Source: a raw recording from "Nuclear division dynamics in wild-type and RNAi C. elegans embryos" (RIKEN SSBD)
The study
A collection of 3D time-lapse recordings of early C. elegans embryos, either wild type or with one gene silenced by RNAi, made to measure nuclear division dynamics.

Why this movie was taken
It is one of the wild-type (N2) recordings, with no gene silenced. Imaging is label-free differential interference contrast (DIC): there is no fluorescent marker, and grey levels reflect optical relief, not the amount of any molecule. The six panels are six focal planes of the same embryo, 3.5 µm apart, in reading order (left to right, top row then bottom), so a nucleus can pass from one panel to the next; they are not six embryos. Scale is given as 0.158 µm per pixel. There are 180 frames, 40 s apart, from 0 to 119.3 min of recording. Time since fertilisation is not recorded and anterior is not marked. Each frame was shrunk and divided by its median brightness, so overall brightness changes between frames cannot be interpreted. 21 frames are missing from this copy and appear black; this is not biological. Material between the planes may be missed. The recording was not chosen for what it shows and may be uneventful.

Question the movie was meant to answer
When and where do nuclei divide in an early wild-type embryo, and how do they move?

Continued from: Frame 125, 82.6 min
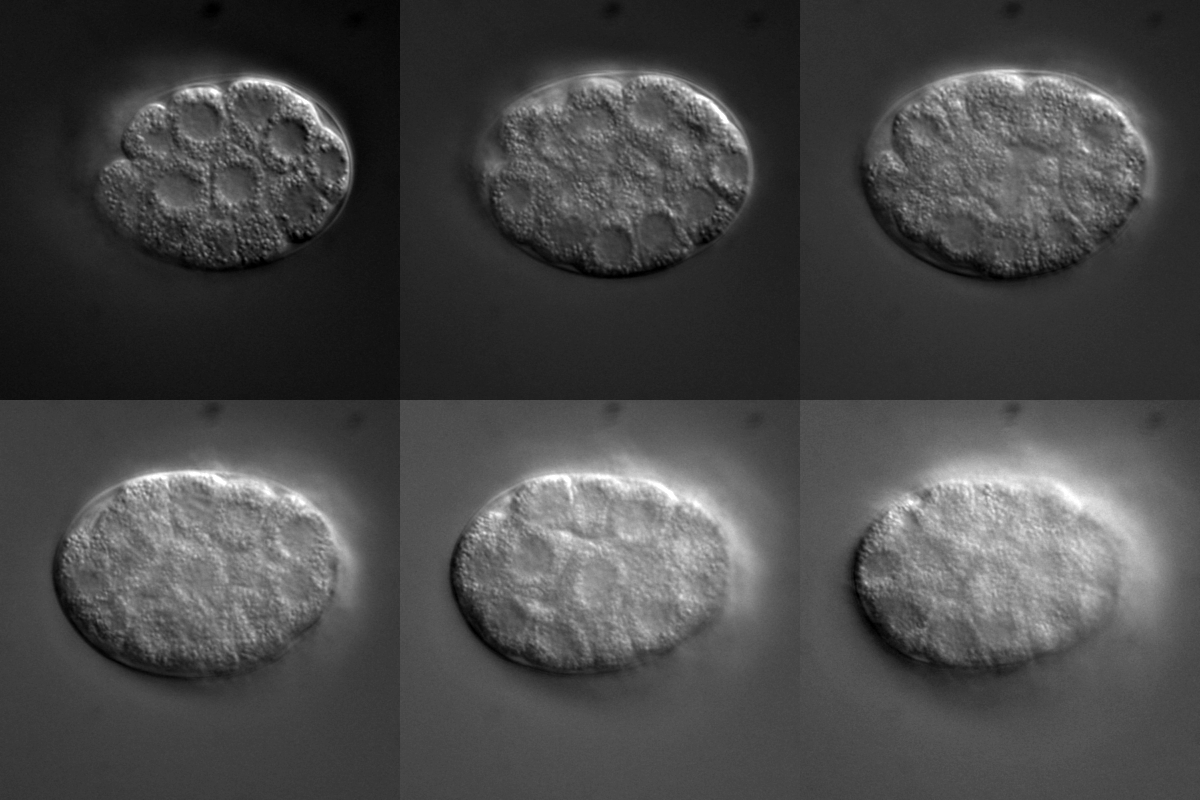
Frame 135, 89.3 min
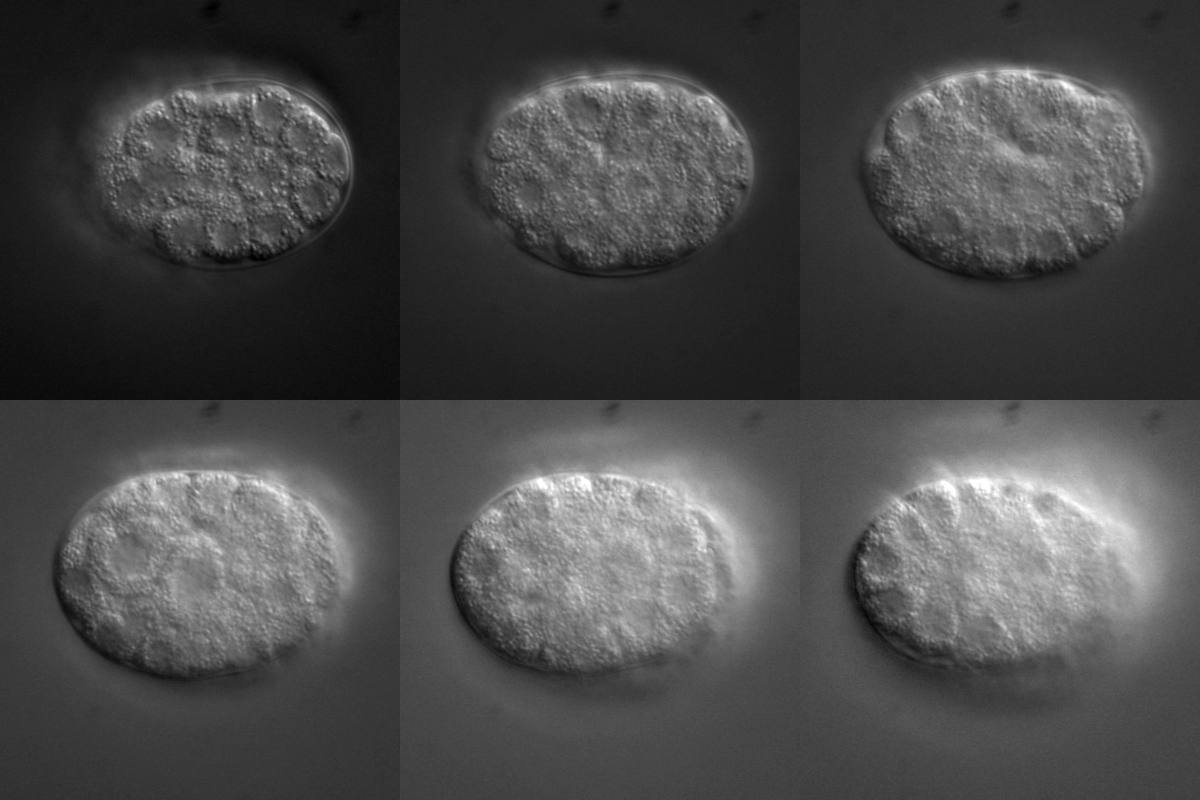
The AB descendants have gone through another division round, now less synchronously than before. AB nuclei along one margin of the second plane fade by about 84–86 min, while others in the top plane keep sharp edges until 86.0 min. Nearly all are lost or diffuse by 87.3–88.0 min, and by 89.3 min more numerous, smaller clear nuclei occupy smaller cells, consistent with completed mitosis and nuclear rebuilding. This comes about 25 minutes after their last anaphase, confirming that the cycle is lengthening. About 32 AB cells are expected, but I cannot count them. The rounded surface bulges also smooth out, probably as mitotic cortical tension falls.

Deep inside, the two large nuclei attributed to Ea and Ep stay undivided through this AB round and move one plane further in: the central one is sharpest in the fifth plane until 84.6 min and in the fourth from about 85.3 min, and its posterior neighbour follows by 87–89 min. Each has now moved about two planes, roughly 7 µm, from the deepest plane since about 72 min, which supports ingression of slow-cycling E daughters. A central cleft opens in the third plane, above them, from about 87 min; it may be a small blastocoel space, or a separation between dividing neighbours. A crisp nucleus at one end of the deepest plane also does not divide.

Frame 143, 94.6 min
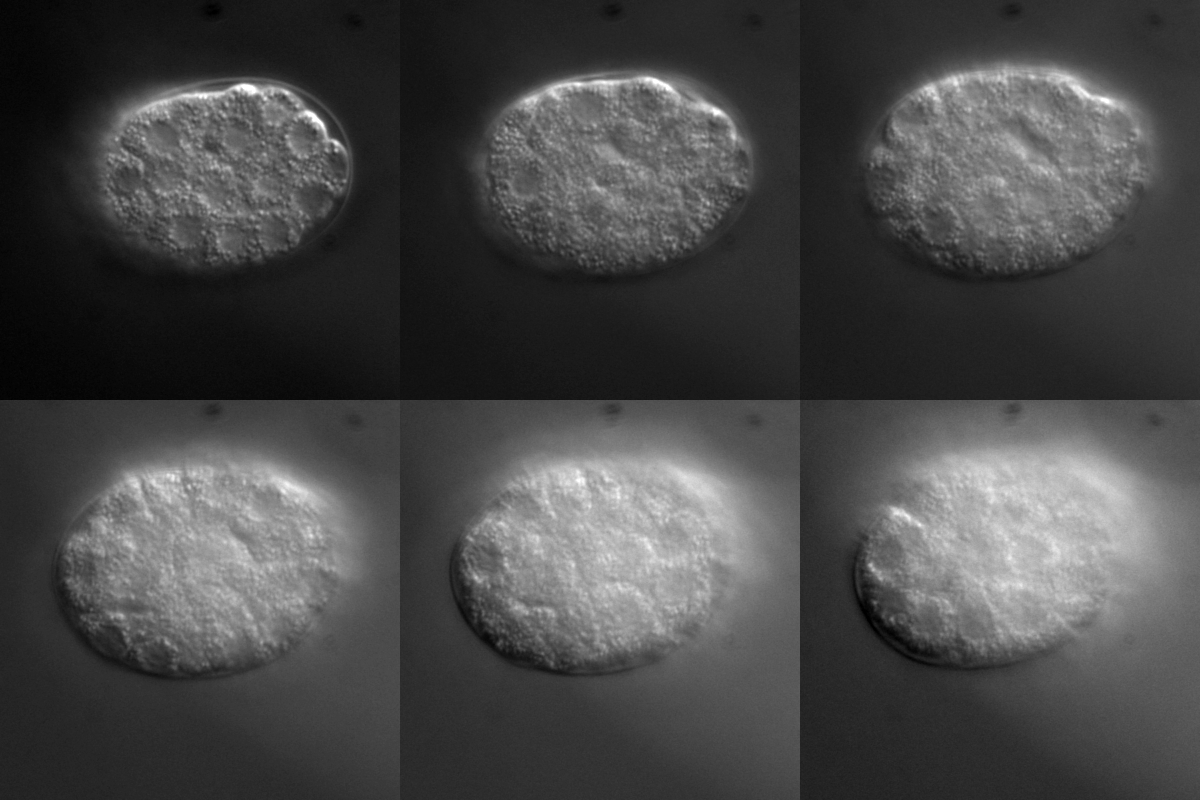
The E daughters, now deep inside, are probably entering their own division, while the AB descendants return to interphase. The central large nucleus in the fourth plane softens from about 90.6–92.0 min and its posterior neighbour by about 92.6–94.6 min. These frames become hazy, so the exact moment is uncertain and no furrow or daughter pair can be assigned. The loss falls about 38–40 min after E's own cleavage near 54 min, close to the 40–42 min cycle of Ea and Ep in other embryos (PMC4152275), which strengthens their identity and the case that they have ingressed.

In the top plane the small AB nuclei enlarge into distinct, evenly spaced discs by 94.6 min, confirming that the last AB division is complete. Import through new nuclear pores and chromatin decondensation probably drive this growth.

The surface, smooth at 89.3 min, becomes lobed along one margin near the anterior end. A notch opens across the upper three planes from 91.3 min, is deepest around 92.6–94.0 min, then becomes shallower, and the cells draw slightly away from the eggshell. At least one bulging cell there has a clear nucleus at 94.6 min, so mitotic rounding alone is a poor explanation. Local cortical contraction, late cytokinesis or ingression of a neighbour are possible, but I cannot tell which.

At the posterior end of the deepest plane, a cell keeps its nucleus while a cleft sets it apart from 92.0 min. The central cleft in the third plane persists for over five minutes, which favours a small blastocoel space over a transient gap between dividing cells.

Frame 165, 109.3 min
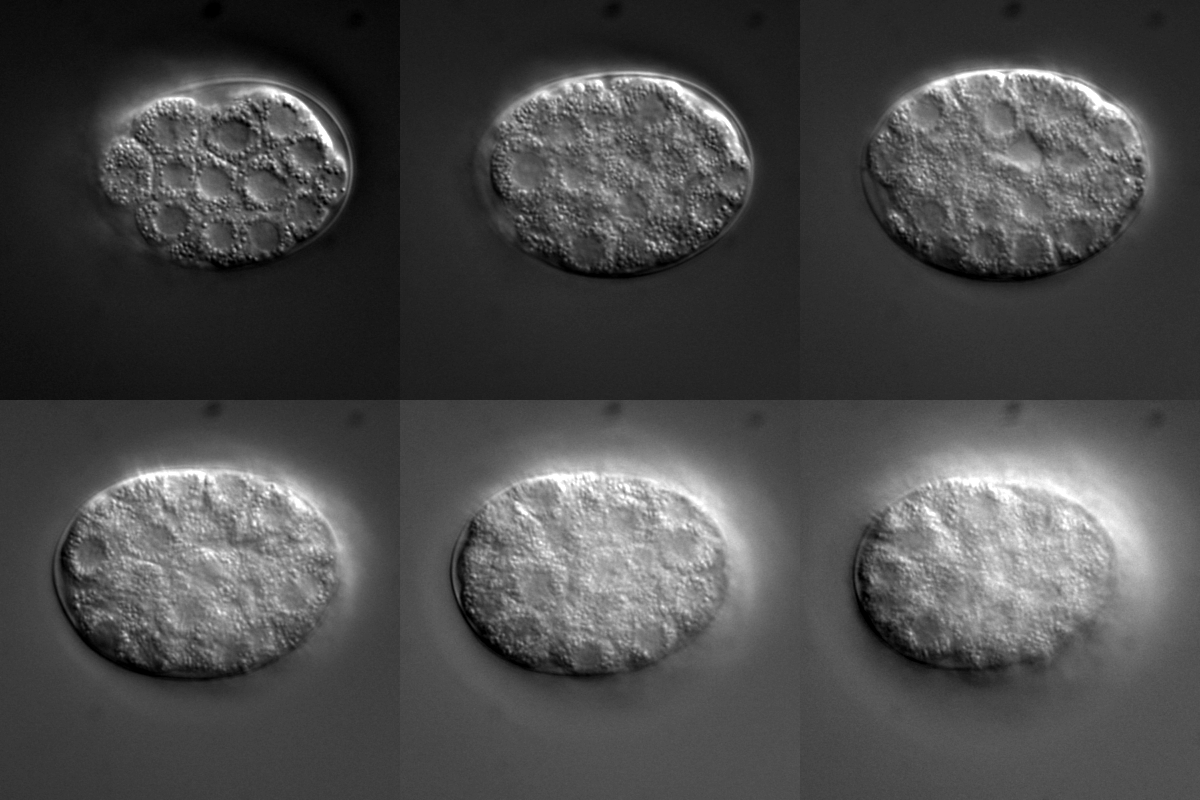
The AB descendants stay in a lengthened interphase while a few deeper cells divide out of step with them. In the top plane the AB nuclei enlarge and sharpen into closely spaced discs by 109.3 min, about 21 minutes after their last mitosis, and none has clearly lost its edge. DNA replication and slower cell-cycle entry probably occupy this time.

At the posterior end of the deepest plane, the cell set apart earlier has a large nucleus at 97.3 min that fades by 99.3 min. A cleft opens there around 102.0–104.6 min, smaller clear areas follow by 106.6 min, and neighbours then flatten together. This suggests a local division, though depth shifts could contribute and its lineage is unknown.

The earlier surface notch becomes shallower, but top-plane cells later bulge along another margin while keeping their nuclei. This could be local repacking, or rounding that precedes envelope breakdown. The central cleft in the third plane persists past 106 min and then narrows, supporting a small blastocoel space. The internalised E cells beneath it could be filling it, but their outlines cannot be followed here.

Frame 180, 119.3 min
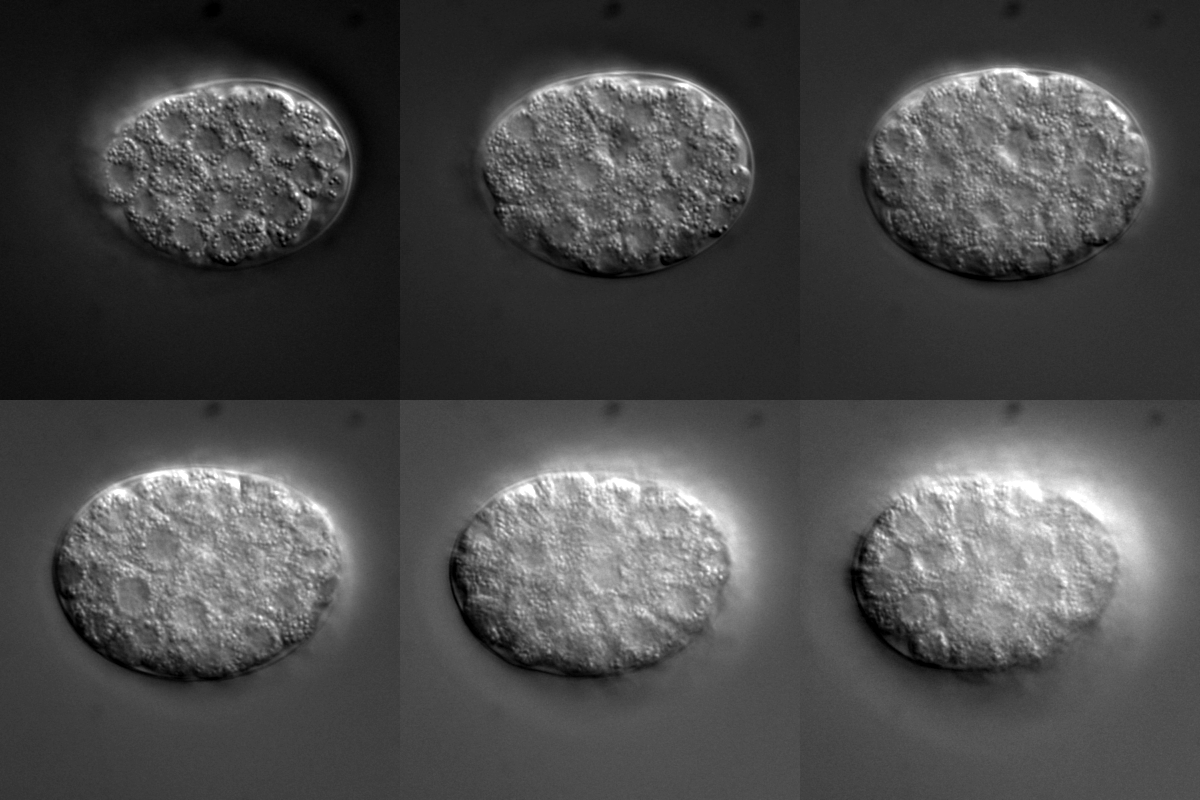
The AB descendants have gone through another division round, so the surface now carries more and smaller cells. Large AB nuclei are still recognisable in the top plane at 112.6 min, though several have softer edges as their cells bulge apart, consistent with rounding before mitosis. By 114.6 min most are gone or diffuse, and from 116.0 min smaller clear nuclei return, more numerous by 119.3 min, consistent with anaphase and envelope reassembly. This comes about 26 minutes after their last mitosis, similar to the previous interval. About 64 AB cells are expected, but I cannot count them. The outline then smooths as cells probably relax and adhere.

Distinct nuclei in the fourth plane persist at 117.3–119.3 min, so some deeper cells follow another schedule; their lineage cannot be assigned. The central cleft is still clear in the third plane at 112.6 min, then contracts to a small spot, while a hollow appears above it in the second from about 114 min. Cells may be closing or displacing the blastocoel as more of them move inward, but no individual cell can be followed doing so in this interval.

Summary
The embryo divides without visible growth, splitting one cell into many within a fixed eggshell. Each cycle rebuilds yolk-free nuclei, enlarges them, breaks them down, and cleaves the cell along spindle-set planes. P0 had met pronuclei at 0 min and cleaved unequally by 5.3 min. AB divided at 18–19.3 min and P1 by 20.7 min. The AB daughters divided with a left–right skew at about 30–33 min, EMS at 35–36 min and P2 probably at 38–40 min. MS and E followed at 53–55 min and C at 57–59 min. AB descendants divided in near-synchronous waves at about 45–46, 62–64, 86–89 and 113–117 min, while inner and posterior cells kept other schedules. Two large deep nuclei, probably Ea and Ep, stayed undivided through an AB round, moved about 7 µm inward between roughly 72 and 89 min, and lost their edges at about 91–94 min, which supports the start of gastrulation. Cells rounded in mitosis and flattened afterwards, probably through changing cortical tension and adhesion. The embryo also rolled within its eggshell, fastest from 37.3 min. In other embryos, PAR polarity, inherited cell-cycle regulators and Notch/Wnt signals create these lineage differences; none was measured here. Lineage names rest on position, size and timing.

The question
The movie answers partly: clearly to four cells, fairly well to about fifteen, and mainly by cohort later. Nuclear disappearance, furrows and returning nuclei place P0's division along the long axis (0–6 min), AB's obliquely before P1's (18–20.7 min), the AB daughters' across left–right (30–33.3 min), and EMS's along the long axis (33.3–36 min). C and P3 are supported at 40–42 min, and MS and E cleave along the long axis at 53–55 min. Nuclei move by centring (EMS, 26–28.7 min), by changing depth (P2, about 31 min), with the whole-embryo roll (37.3–42 min), and inward from the ventral side (the two probable E daughters, 72–89 min). Later AB waves appear at 44–50, 60–67, 84–89 and 112–119 min. Crowding, missing frames and sparse planes prevent complete counts, and leave P3's division and the E daughters' cleavage plane unestablished.

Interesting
1. The AB cycle lengthens unevenly: intervals are about 13, 14, 17, 25 and 26 min. In other embryos AB cycle time rises as cell volume falls, mainly through a longer interphase (PMC4309120). The step after the fourth-round AB division at 62–64 min could reflect this, or limiting replication factors, checkpoint activity or zygotic transcription. Confidence in the timing is high, in the cause low. Histone and PCNA reporters, with altered embryo size or checkpoint RNAi, could separate these.

2. The embryo rolls soon after EMS cleavage (37.3–42 min), with opposite nuclear movements on its two sides. This may combine eggshell compression with chiral cortical flow. Confidence in turning is moderate, in its cause low. Comparing mounted and uncompressed embryos, with labelled membranes and myosin, would test it.

3. The two probable E daughters move in by about two focal planes while a surface nucleus keeps its depth, and their nuclei fade 38–40 min after E cleaved, near the 40–42 min cycle known for Ea and Ep (PMC4152275). A central cleft, perhaps a blastocoel, opens above them from about 87 min, is still clear at 112.6 min, then contracts as a hollow appears above it. Confidence in inward movement is fairly high, in lineage moderate, and in cells filling the space low. Membrane imaging with an E-lineage reporter, and apical myosin inhibition, would test this.

